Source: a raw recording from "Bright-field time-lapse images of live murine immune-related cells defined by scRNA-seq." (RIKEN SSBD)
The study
Single live mouse cells were filmed without labels, then isolated by an automated cell picker and profiled by single-cell RNA sequencing, which gave each cell its type. One set covers three cell lines (T cell, leukemia, hematopoietic progenitor); the other covers primary peripheral blood mononuclear cells (CD4+ T, CD8+ T and B cells).

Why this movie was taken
It is one of many recordings in a collection pairing live-cell images with sequencing-defined cell types; it was not chosen for any event. It shows one primary mouse B cell. No treatment, stimulus or control is recorded; medium, temperature and substrate are unknown. Imaging is greyscale bright field, one focal plane, 20x objective, inverted Nikon Ti2-E. There is no reporter: brightness is optical contrast and depends on focus. There are 30 frames, 1 min apart, 0 to 29 min, none dropped or averaged. The field is 32 x 32 µm, enlarged 4x (bicubic) to 400 x 400 px, 0.08 µm per pixel as shown; true sampling is 0.32 µm per pixel. Contrast is fixed. The crop appears re-centred on the cell in each frame (inferred), so travel cannot be read. Any other cell in view is of unknown type.

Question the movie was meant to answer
What do the outline, size and internal texture of this cell look like over 29 min, and do they change or stay the same?

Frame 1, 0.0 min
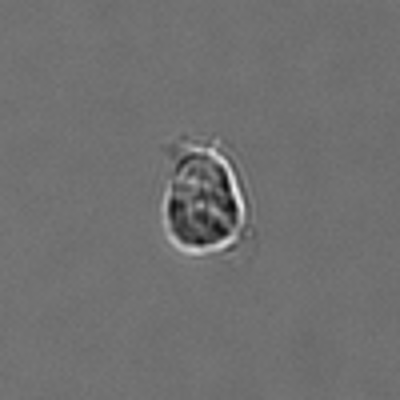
This is a single primary mouse B cell, a small blood lymphocyte whose type was assigned by sequencing after filming. In resting B cells generally, a large nucleus with clumped heterochromatin fills most of the volume, leaving a thin cytoplasmic shell with a few mitochondria. Beneath the membrane, cortical actin and myosin II set tension: an evenly tense cortex keeps the cell round, while local actin assembly pushes out ruffles or a leading edge and myosin contraction can narrow the opposite end. With no stimulus recorded, the film asks whether this cell's outline, size and texture hold steady or are remodelled over half an hour.

The cell begins out of round, about 6 by 8.5 µm, with one broad, smooth end and one narrower end. Faint, thin material projects beyond the narrow end, where the bright rim is also broken along one flank, so the cell is probably extending small actin-based protrusions there; attached debris could look similar. The asymmetry suggests a polarised cortex, but one frame cannot show which end leads or whether the cell crawls. Its continuous border elsewhere and lack of large blebs suggest an intact cell. The mottled interior probably combines chromatin clumps with overlying organelles, which unlabelled bright field cannot separate.

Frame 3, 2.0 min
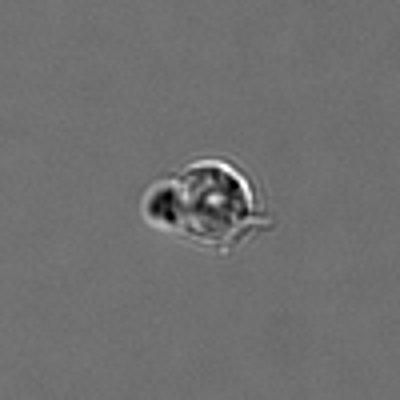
The B cell is actively remodelling its shape: within a minute its egg-shaped body develops a waist, and by 2 min a compact lobe about 3-4 µm across is set off from a rounder body about 6 µm wide. Local actomyosin contraction probably pinches the waist. Followed against the fixed shading of the background, the lobe stays where the broad end lay at the start, while the body swings round it by roughly 75° and by 2 min lies well to one side. So the lobe is probably a part left behind, perhaps adhering, rather than a bulge pushed outward. Because the nucleus normally fills most of a resting B cell, it may also be squeezed.

Thin projections lie away from the lobe at 1 min, and at 2 min two reach out from the opposite side, one about 2 µm long and in line with the body's shift. Such rapid rearrangement favours actin-based protrusions over the attached debris considered earlier. The layout fits a crawling lymphocyte, which extends its front and retracts a rear uropod (PMC2808253), with the lobe at the rear. Cytokinesis is unlikely with such a fast, lopsided constriction. The lobe's darkening may reflect thickness or focus rather than altered contents.

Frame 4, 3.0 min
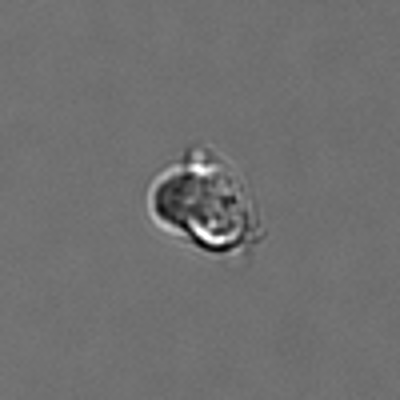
The B cell draws its body back toward the lobe rather than holding the narrow-necked shape. Against the fixed background, the body's centre retreats by more than 1 µm along the line of its last shift, while the lobe's outer edge moves by only about half a micrometre. The lobe broadens from about 4 to 5.5 µm and opens widely into the body, so the waist survives mainly as a notch on one flank. Probably the actomyosin constriction relaxed while cortical tension pulled the two parts together, letting cytoplasm, and perhaps part of the nucleus, pass back into the lobe. A lobe that widens in place looks more like an anchored part than an advancing front, though rotation of a lopsided cell could add to the change.

On the far side, the 2 µm projection is no longer visible, leaving only faint thin material, while a knob about 1 µm across now protrudes from the flank opposite the notch. Small protrusions therefore turn over within a minute, although some may simply have left focus. The lobe's dark patches have faded, supporting an optical cause, and the reversed rim contrast beside the notch suggests that this edge lies at another height.

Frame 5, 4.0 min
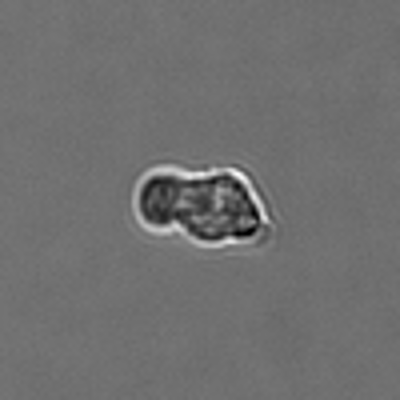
The B cell stretches back out along its axis, so the retreat at 3 min was only temporary. Its length rises to about 10.5 µm, and the rounded lobe is set off again by a notch on one flank and a shallower hollow opposite, leaving a neck roughly 4-5 µm wide. Against the fixed background, the lengthening comes almost entirely from the end away from the lobe, which advances about 2 µm in the same direction as at 2 min; the lobe's outer edge barely moves. Probably the body pushes out by actin assembly while the lobe holds its place and cortical myosin tightens the neck between them.

The advancing end tapers to a blunt corner with only faint thin material beyond it, and the flank knob is no longer visible, either withdrawn or out of focus. A lobe that stays put while the other end moves out and back fits an attached rear, or uropod, better than a leading edge, and weakens the single short-lived bleb idea. The rim is now nearly uniform, so the cell may also have tipped flatter into focus about its held end; part of the lengthening could be tilt.

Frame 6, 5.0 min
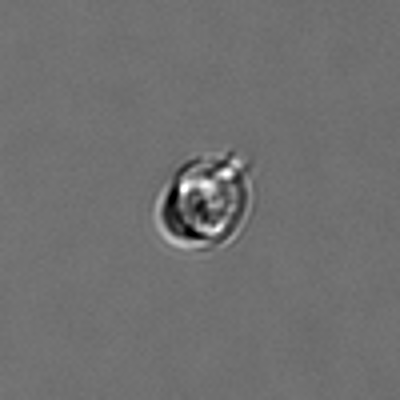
The B cell abruptly loses its long, waisted form: the separate lobe and neck are replaced by a compact, nearly round outline, about 7 µm wide without its projection. Against the fixed background, its centre moves back nearly 2 µm onto the place the lobe has held since 1 min. Probably contraction, or relaxation of the neck under cortical tension, pulled the extended body back to this spot, which the lobe may have been gripping. Equally, a cell held at one end may have tipped upright, so that we look along its axis; the strongly changed rim and interior contrast favours at least some tilt. Either fits an unchanged volume.

A smooth crescent now caps the side nearest the former lobe, perhaps the lobe partly overlapping the body. Opposite it, a short projection with a bright, thick base reaches past the border, possibly a gathered remnant of the withdrawn end or a fresh ruffle. Polarity therefore seems to persist, with the axis turned. The ringed interior about 4-5 µm across could be the nucleus, but overlapping layers could produce it too.

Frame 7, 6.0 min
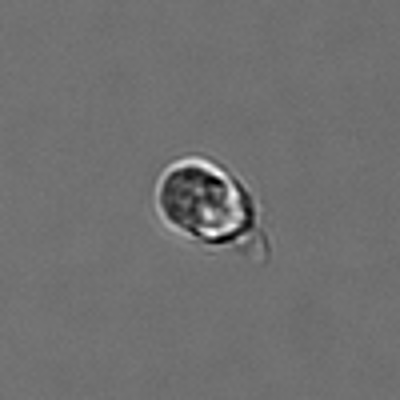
The B cell has given up its compact form and become egg-shaped again, about 8.5-9 by 6 µm, close to its starting size. So the rounding at 5 min was brief and reversible, consistent either with cortical tension easing or with a tipped cell lying flat again. No neck or separate lobe has returned. The broad, smooth end still sits on the place the lobe held, while the body has moved out about 1.5 µm in a new direction.

From the narrower end the cell now extends a thin, curved, sheet-like projection 2-3 µm long. It lies about 90° around the outline from the short projection of a minute ago, so the whole cell may have swung round with its protrusion, or it may have withdrawn one and built another by local actin assembly. The body has shifted toward the sheet, which favours a leading ruffle over membrane trailing from a uropod. The closed ring inside has opened into a bright arc along the narrow end, which suggests a sloping or overlapping cell edge and weakens the earlier reading of it as a nucleus.

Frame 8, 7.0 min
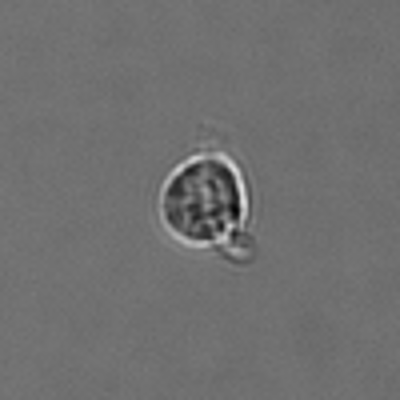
The B cell pulls back from the side it has just extended, leaving a compact appendage there, with a very thin protrusion nearly opposite. Where the curved sheet stood a minute ago, a knob about 2.5-3 µm across joins the body through a narrower base, while the body's centre has retreated about 1 µm from that side toward its resting place. Probably the cell gathered the advancing membrane into the knob as actomyosin drew the body back, though a small bleb at the same site could look similar. Because the body had been moving toward this site, the knob is more likely a withdrawn ruffle than a uropod. A faint fan, reaching about 2.5 µm from the far side, is probably a new actin-driven lamellipodium, so the cell may now be protruding at two places.

Meanwhile the main body rounds to about 7 by 7.5 µm, perhaps as cortical tension evens out or the cell tips. The bright arc at the narrow end has gone and the rim is nearly even, supporting a sloping edge as the arc's cause. The interior remains mottled, with no sign of lasting change in its contents.

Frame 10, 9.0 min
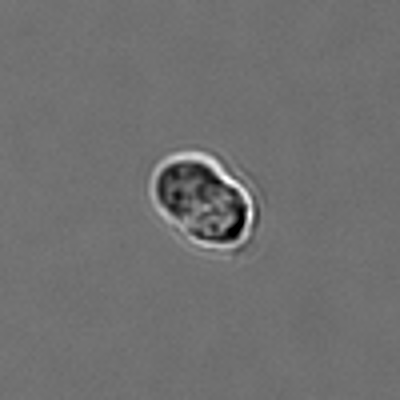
The B cell extends again toward the side that carried the knob, passing from a round body to a two-lobed form. By 8 min the knob's narrow junction is gone: the cell broadens toward that end and lengthens to about 9 µm, with a ragged, thin projection about 2 µm long at its tip. By 9 min that end is a smooth lobe about as wide as the other, and the cell keeps its length of about 9 µm with a shallow waist. Its centre has moved about 1.5 µm from its resting place, toward the new lobe, while the older rounded end has stayed near its former position.

Probably cytoplasm, and perhaps part of the nucleus, moved into the advancing end behind its ragged membrane, while cortical tension held the waist. A filling bleb could add to the advance. The fan on the opposite side is already gone at 8 min, so it was short-lived or left focus, and the cell did not extend that way. Tilting could still explain part of the change. The broad waist and earlier reversals argue against division, and the dark crescent in the new lobe may be optical.

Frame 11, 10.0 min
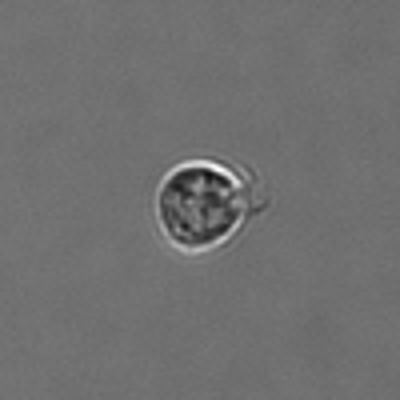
The B cell pulls out of its two-lobed form within a minute and becomes a compact, rounded teardrop, about 7.5 by 6.5 µm instead of about 9 µm long. The shallow waist is gone, and its centre lies again within about half a micrometre of the place it occupied when compact at 5 and 7 min, so the extended lobe was drawn back into the part that stayed put. This further weakens any idea of division. Probably the cortical constriction relaxed and tension rounded the cell at a spot where it may be attached; tipping on end could also contribute, and either fits a roughly unchanged volume.

The cell is still polarised. It narrows slightly toward the side nearest the withdrawn lobe, where a thin, slightly curved process about 2 µm long sticks out and the bright rim is interrupted for about 2 µm. This could be a new actin-based protrusion or a membrane tether left as the lobe withdrew. As at 5 min, compaction comes with a short projection, suggesting repeated stretching and rounding. The dark crescent has vanished, supporting its optical origin, while the mottled interior remains.

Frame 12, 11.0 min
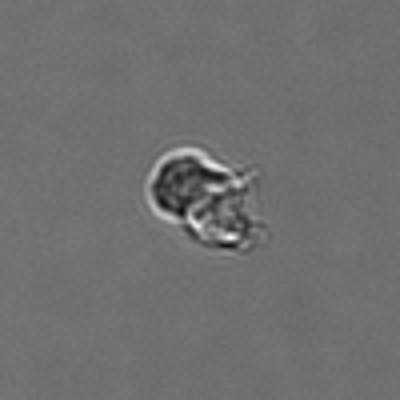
The B cell breaks out of its rounded form within a minute, stretching to about 9 µm and splitting into two unlike parts: a smooth, round lobe about 5 µm wide and an angular, ruffled end. A notch marks the junction on one flank, leaving a neck near 5 µm. The lobe lies over the cell's resting place, while the ruffled end reaches nearly 3 µm farther out than any edge did a minute ago. Probably actin assembly drives this end forward while actomyosin contraction narrows the cell behind it. It carries a straight spike about 2 µm long at one corner and a thin, rounded veil of membrane at the other.

This end lies on the side that bore the process and the rim gap at 10 min, so that site was probably an active protrusive zone, making a leftover tether less likely. The ruffled end is therefore the advancing one here and the smooth lobe the held rear, which may contain much of the nucleus, though no nuclear border is clear. Bright lines across the ruffled end and its reversed edge contrast suggest folded membrane at another height, so tilting could exaggerate the change.

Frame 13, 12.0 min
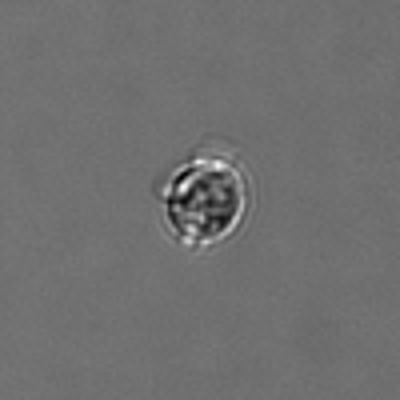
The B cell collapses its stretched, two-part form within a minute, falling from about 10 µm long to a nearly round 6.5 by 7 µm, with no neck or notch left in the outline. Probably the constriction relaxed and cortical tension drew both parts into one body. The smaller footprint suggests that the cell became taller or tipped on end, rather than lost volume. Compact forms at 5, 10 and now 12 min make this a recurrent, reversible change at uneven intervals.

Rounding has not made the border uniform. The spike and veil are gone, and the side that was ruffled is now smooth, while a faint cap reaches about 1.5 µm beyond the border roughly a quarter-turn away and a small bump marks another flank. Either the protrusive site moved or the whole cell turned. A short bright band inside, edged by dark, is probably a membrane fold or the overlapped former neck, which supports some tipping. The coarser mottling cannot be assigned to chromatin, because overlap and focus have also changed.

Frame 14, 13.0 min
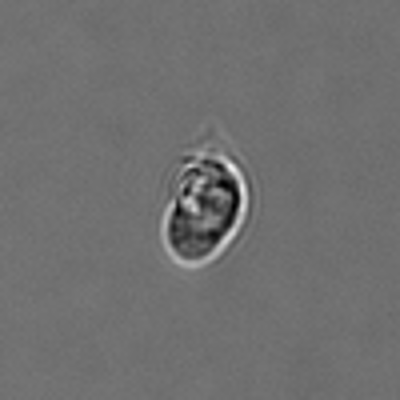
The B cell elongates again within a minute, from a nearly round 6.5 by 7 µm to about 9 by 5.5-6 µm, so the compact state at 12 min was as brief as the earlier ones. It now has a smooth, rounded end and an opposite, ruffled end. The smooth end remains over the cell's resting place, and the body has moved out about 2.5 µm in a direction it has not taken since the first minute. A one-sided notch between the ends lies near the small bump of a minute ago, while the other flank stays smoothly curved. Probably contents flow toward the ruffled end as actomyosin tightens unevenly at the notch; a tipped cell lying flat again about its held end would also lengthen.

From the ruffled end, a thin, tapering sheet reaches about 2.5 µm, on the side where the 1.5 µm cap stood. The cell thus extended where it already bore a protrusion, so actin assembly at that site probably led the movement; trailing membrane is less likely, because the body moved toward it. Layered arcs inside that end suggest folded or overlapping membrane. The short bright band has gone, which suits a transient fold, and the mottling elsewhere shows no clear lasting change.

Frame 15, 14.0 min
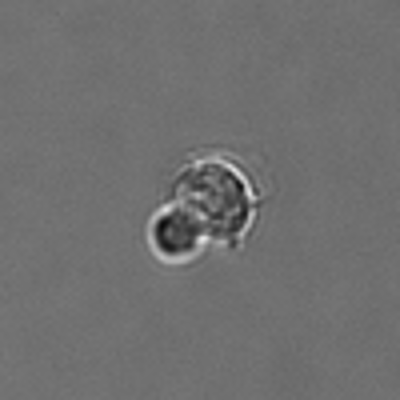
The B cell tightens its waist from one side to both, converting the broad, smooth end of a minute ago into a compact round lobe about 4-4.5 µm across, joined to a body about 6.5 µm wide through a neck near 4 µm. The existing notch persists and a second appears on the opposite flank. The lobe stays over the cell's resting place, and the body's centre now lies about 3 µm from it, its farthest so far. This probably means that actomyosin contraction has spread around the neck while most of the contents have moved out into the body, leaving the lobe as a pinched, perhaps attached, rear. The overall length stays close to 9.5 µm, so contents are mainly redistributed.

The form resembles that at 2 min, including a dark lobe, so pinching also recurs. A lobe that does not advance fits a uropod better than a leading edge. The mottled body may hold most of the nucleus, but the lobe's smooth, dark look could come from its different height in the focal plane.

Meanwhile the 2.5 µm sheet is no longer visible, and only a spike and a knob, each about 1 µm, stand out from the body, none from the lobe. Protrusive activity therefore still lies away from the lobe.

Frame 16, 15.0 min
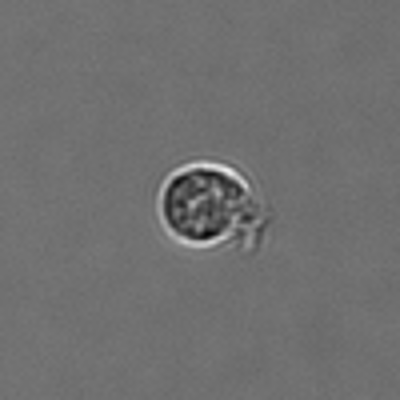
The B cell resolves its pinched form within a minute into one smooth, nearly round body about 7 µm across, with a crumpled appendage reaching about 2-2.5 µm beyond it. Against the fixed background, the body moves back about 3 µm, onto the place where the lobe stood, so the lobe neither advanced nor withdrew: the rest of the cell returned to it. Probably the neck widened and cytoplasm and nucleus passed back through it, leaving membrane of the emptied part gathered as a ruffled remnant. A cell tipping upright on an attached lobe could look similar. The return suggests that the rear failed to let go; in migrating T cells, detaching the rear needs Rho signalling (PMC2808253).

The appendage lies between the sites of the earlier spike and knob, so this protrusive region probably persisted. Its folded, uneven membrane and the interrupted rim at its base suit a collapsed ruffle better than a uropod, because it belongs to the side the cell has just left. Mottling now fills the round body, so the lobe's smooth darkness was not a lasting change. The smaller footprint probably means a taller cell, without implying volume loss.

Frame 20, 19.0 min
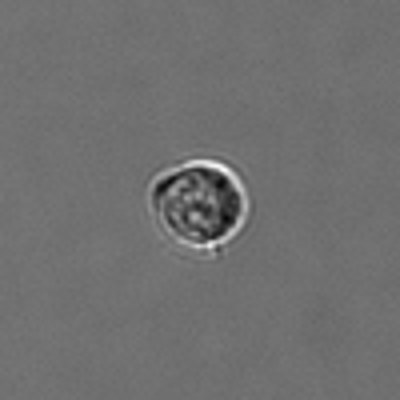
The B cell goes through another full stretch-and-round cycle. At 16 min it is a round body about 7 µm across, in its usual place. By 17 min it is about 9 µm long, with a one-sided notch between a smooth lobe, still at that place, and a ruffled, spiky end that has carried the body's centre almost 3 µm away, roughly opposite to its direction at 14 min. At 18 min it is again nearly 7 µm across with no neck or clear projection, back within a few tenths of a micrometre of where it was. Probably actin assembly extends the ruffled end and local actomyosin contraction cuts the notch, then tension pulls the body back to an attached lobe; tipping could exaggerate both steps.

The crumpled appendage of 15 min is gone by 16 min, when a thin process of about 2 µm stands almost opposite, so the cell either rotated or replaced the protrusion. The new side then stays distinctive: it ruffles at 17 min, has a weak rim at 18 min, and swells into a smooth shoulder by 19 min as the centre shifts about 1 µm that way, perhaps a small bleb or a new advance. A separate knob under 1 µm now marks another flank. The persistent mottling shows no lasting change in contents.

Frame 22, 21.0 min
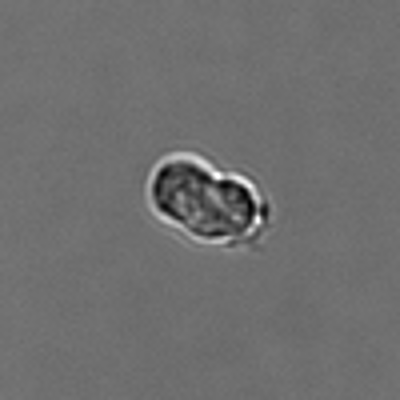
The B cell stretches again over two minutes, its body swinging round a lobe that stays in place. The shoulder seen at 19 min has been withdrawn: by 20 min that flank lies about 2 µm farther in, and the rounded lobe sits over the cell's resting place. The body extends instead where the small knob stood at 19 min, with its centre almost 3 µm out. By 21 min the cell is about 9.5 µm long, and the body has turned a further 35° or so around the lobe. The waist, about 5 µm wide, now lies roughly 4.5 µm from the lobe's tip rather than 3.5 µm, so some contents may have passed back into the lobe, though tilt could also change these distances. A fixed lobe beside a swinging, protruding body supports an attached rear and a mobile front.

At 20 min the front end spreads a thin veil about 1 µm wide and a corner spike near 2 µm. By 21 min it carries only a small, dense knob and faint strands, as if membrane was gathered or withdrawn before the body followed. An oblique pale band beside the notch is probably a membrane fold, not a division plane. The mottling persists.

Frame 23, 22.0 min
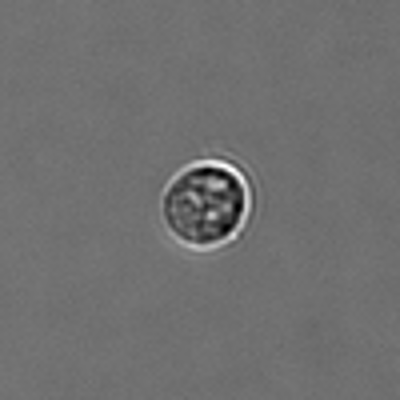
The B cell drops its waisted form within a minute and becomes a smooth, nearly circular body about 6.5-7.5 µm across instead of 9.5 µm long. The lobe and body have merged, and the centre is back within half a micrometre of its usual resting place after standing about 2.5 µm away. Probably the actomyosin constriction relaxed and cortical tension drew the body onto the attached lobe and rounded it; the smaller footprint at unchanged volume would make the cell taller. A lobed cell tipped upright on its held end would also look round.

Unlike the compact forms at 5, 10, 12, 15 and 16 min, but like that at 18 min, it shows no clear projection: the knob and strands have gone, leaving at most a tiny bright point on the rim. They may have been withdrawn, or lie above or below the body, so the link I drew at 10 min between compaction and a short projection does not always hold. The thicker, higher-contrast rim on one side hints at remaining asymmetry or tilt. Coarser bright patches inside could be folds, organelles or overlapping layers in a taller cell, and are not evidence of changed chromatin.

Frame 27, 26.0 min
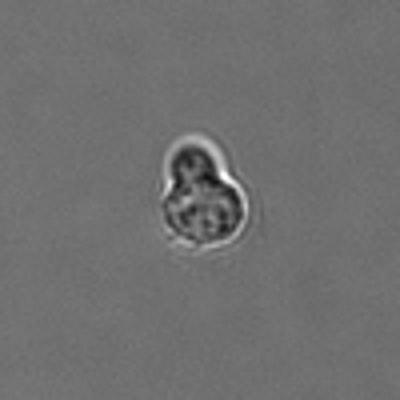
The B cell stays largely compact and in place for about two minutes and then extends again, so the smooth state at 22 min was a pause. At 23 min it draws out one pointed corner with a faint strand about 1 µm long. By 24 min it is nearly round again, about 7 µm across, with no clear projection. Probably a small protrusion formed and was withdrawn under fairly even cortical tension, though tipping could hide it.

Polarity returns at 25 min, when a thin wedge reaches about 2 µm from one side, the body shifts about 1.5 µm toward it, and a blunt corner is left on another side; a few short spikes stand on the flank beside that corner. By 26 min the body has swung about 60° round this corner and its centre lies 3 µm out, while the corner itself has become a lobe nearly 5 µm wide, set off by notches on both flanks but still over the resting place. The cell is now about 9 µm long. So the lobe probably formed by actomyosin pinching an attached rear as the body moved off, not by contents being driven outward. Its mottled interior argues against an empty new bleb. Ragged, thin membrane lies at the opposite, advancing end, repeating the earlier polarity.

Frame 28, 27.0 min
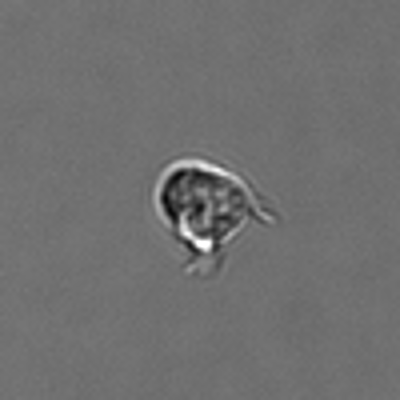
The B cell gives up its lobed form within a minute, but this time it rounds only partly and extends thin membrane at two places. Its main body shortens to roughly 7-7.5 µm, and both notches disappear. Its smooth side stays where the lobe was, while its centre still lies about 2 µm out, having swung another 35° or so round that side. So the neck probably widened and the body was drawn partly back onto its attached rear without fully returning; tipping could add to the shortening.

A slender process about 2-2.5 µm long continues from one flank, while a frayed sheet nearly 2 µm long spreads from the end that carried ragged membrane at 26 min. The body's new direction falls between the two. The frayed end therefore probably stayed protrusive, while the process is new or newly in focus. Actin assembly could build both, but retraction fibres left as the body swung past would look similar. Beside the sheet, a very bright arc within the outline probably marks a steep fold or overlapping edge, as at 6 min. The mottling persists, with no clear lasting change in contents.

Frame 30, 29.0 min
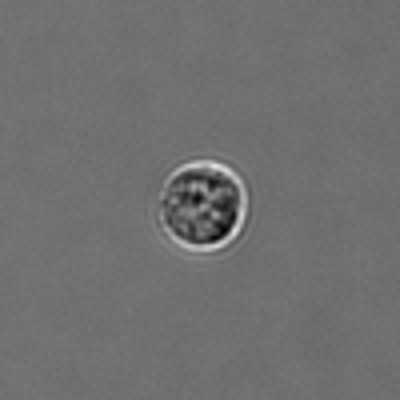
The B cell withdraws its projections and rounds up within a minute, then holds that shape to the end of the film. By 28 min the slender process, frayed sheet and bright fold have gone, leaving a smooth, nearly circular body a little under 7 µm across that keeps its size and outline at 29 min. Its centre is again within about 0.7 µm of the resting place to which it has returned after every excursion. Probably protrusive actin disassembled or was pulled in while cortical tension drew the body back to its attachment and rounded it. Two successive smooth frames make a tipped, lobed cell less likely, but cannot show whether this is another pause or a lasting stop.

The intact border without blebs gives no sign of death. Individual mottles still shift between 28 and 29 min, so the contents may be moving or the cell turning, though focus could contribute. Over 29 min, then, the outline was repeatedly and reversibly remodelled around one spot without lasting travel, while the footprint changes imply no clear volume change and the mottled texture persisted overall.

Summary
This B cell behaves as a polarised lymphocyte that repeatedly stretches out from one spot and is drawn back to it. It starts egg-shaped at 0 min, then pinches into a lobe and body by 2 min. Stretched or waisted forms about 9-10.5 µm long recur at 4, 9, 11, 13-14, 17, 20-21 and 26 min. Between them the cell becomes compact, about 6-7.5 µm across, notably at 5, 10, 12, 15-16, 18 and 22-24 min, and it ends smooth and round at 28-29 min. Most switches take about a minute.

A faint fixed pattern in the background lets the cell be followed despite the re-centred crop, if the stage held steady. In compact frames its centre always lies within about 0.7 µm of one place. In stretched frames the smooth lobe stays there, while the ruffled end reaches about 3 µm farther out, in directions that change from cycle to cycle. So the ruffled end advances and the lobe is probably an attached rear. Probably actin extends the front, actomyosin narrows the neck, and tension pulls the body back when the rear does not let go. Tipping about the held end may exaggerate some changes, and neither division nor death is seen.

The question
The movie answers this partly. The outline clearly changes, repeatedly and reversibly: egg-shaped with thin projections at 0 and 6 min, lobed at 2, 14 and 26 min, compact at 12 min, shouldered at 19 min and smoothly round at 29 min.

Size is answered less well. Length varies from about 7 to 10.5 µm and footprint from about 33 to 50 µm², but one focal plane gives no height, so volume cannot be measured; nothing requires it to change.

The texture stays mottled overall, while individual patches shift between frames, including 28 and 29 min. Folds, focus and cell rotation prevent assigning these patches to chromatin or organelles, so lasting internal change can be neither shown nor excluded.

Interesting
1. The cell repeats a crawling-like cycle without leaving its place, with no recorded stimulus. Two other B cells of the collection, followed the same way, moved well over 100 µm, mostly in one direction, by crawling or drift, so this one is probably held. In T cells with the Rho effector kinase ROCK inhibited, the tail can stay attached while a ruffling body moves on (PMC2808253), so failed rear detachment is one explanation; a sticky spot or debris under the cell is another. I am confident of the returns, but not of the cause. Imaging the contact zone with actin, myosin II and DNA labels, on adhesive and non-adhesive substrates and with a myosin inhibitor such as para-nitroblebbistatin, would test it.

2. The smooth lobe trails and the ruffled end leads. In every frame with the centre more than 1 µm out, the shift points away from the smooth, bright-rimmed side. A crawling CD8+ T cell of the collection has the same form and mostly moves with its ruffled end first. Confidence is high for the pattern and moderate for calling the lobe a uropod; a marker such as phosphorylated ERM proteins would decide.

3. Compact forms up to 16 min carry a projection, whereas those at 18, 22, 24 and 28-29 min show none that is clear. Protrusion between excursions may be waning, but the body still moves about 3 µm out at 26 min, so motility as a whole has not clearly declined. Confidence is low for one cell. Longer films of many cells, varying temperature and light dose, would show whether this is chance.

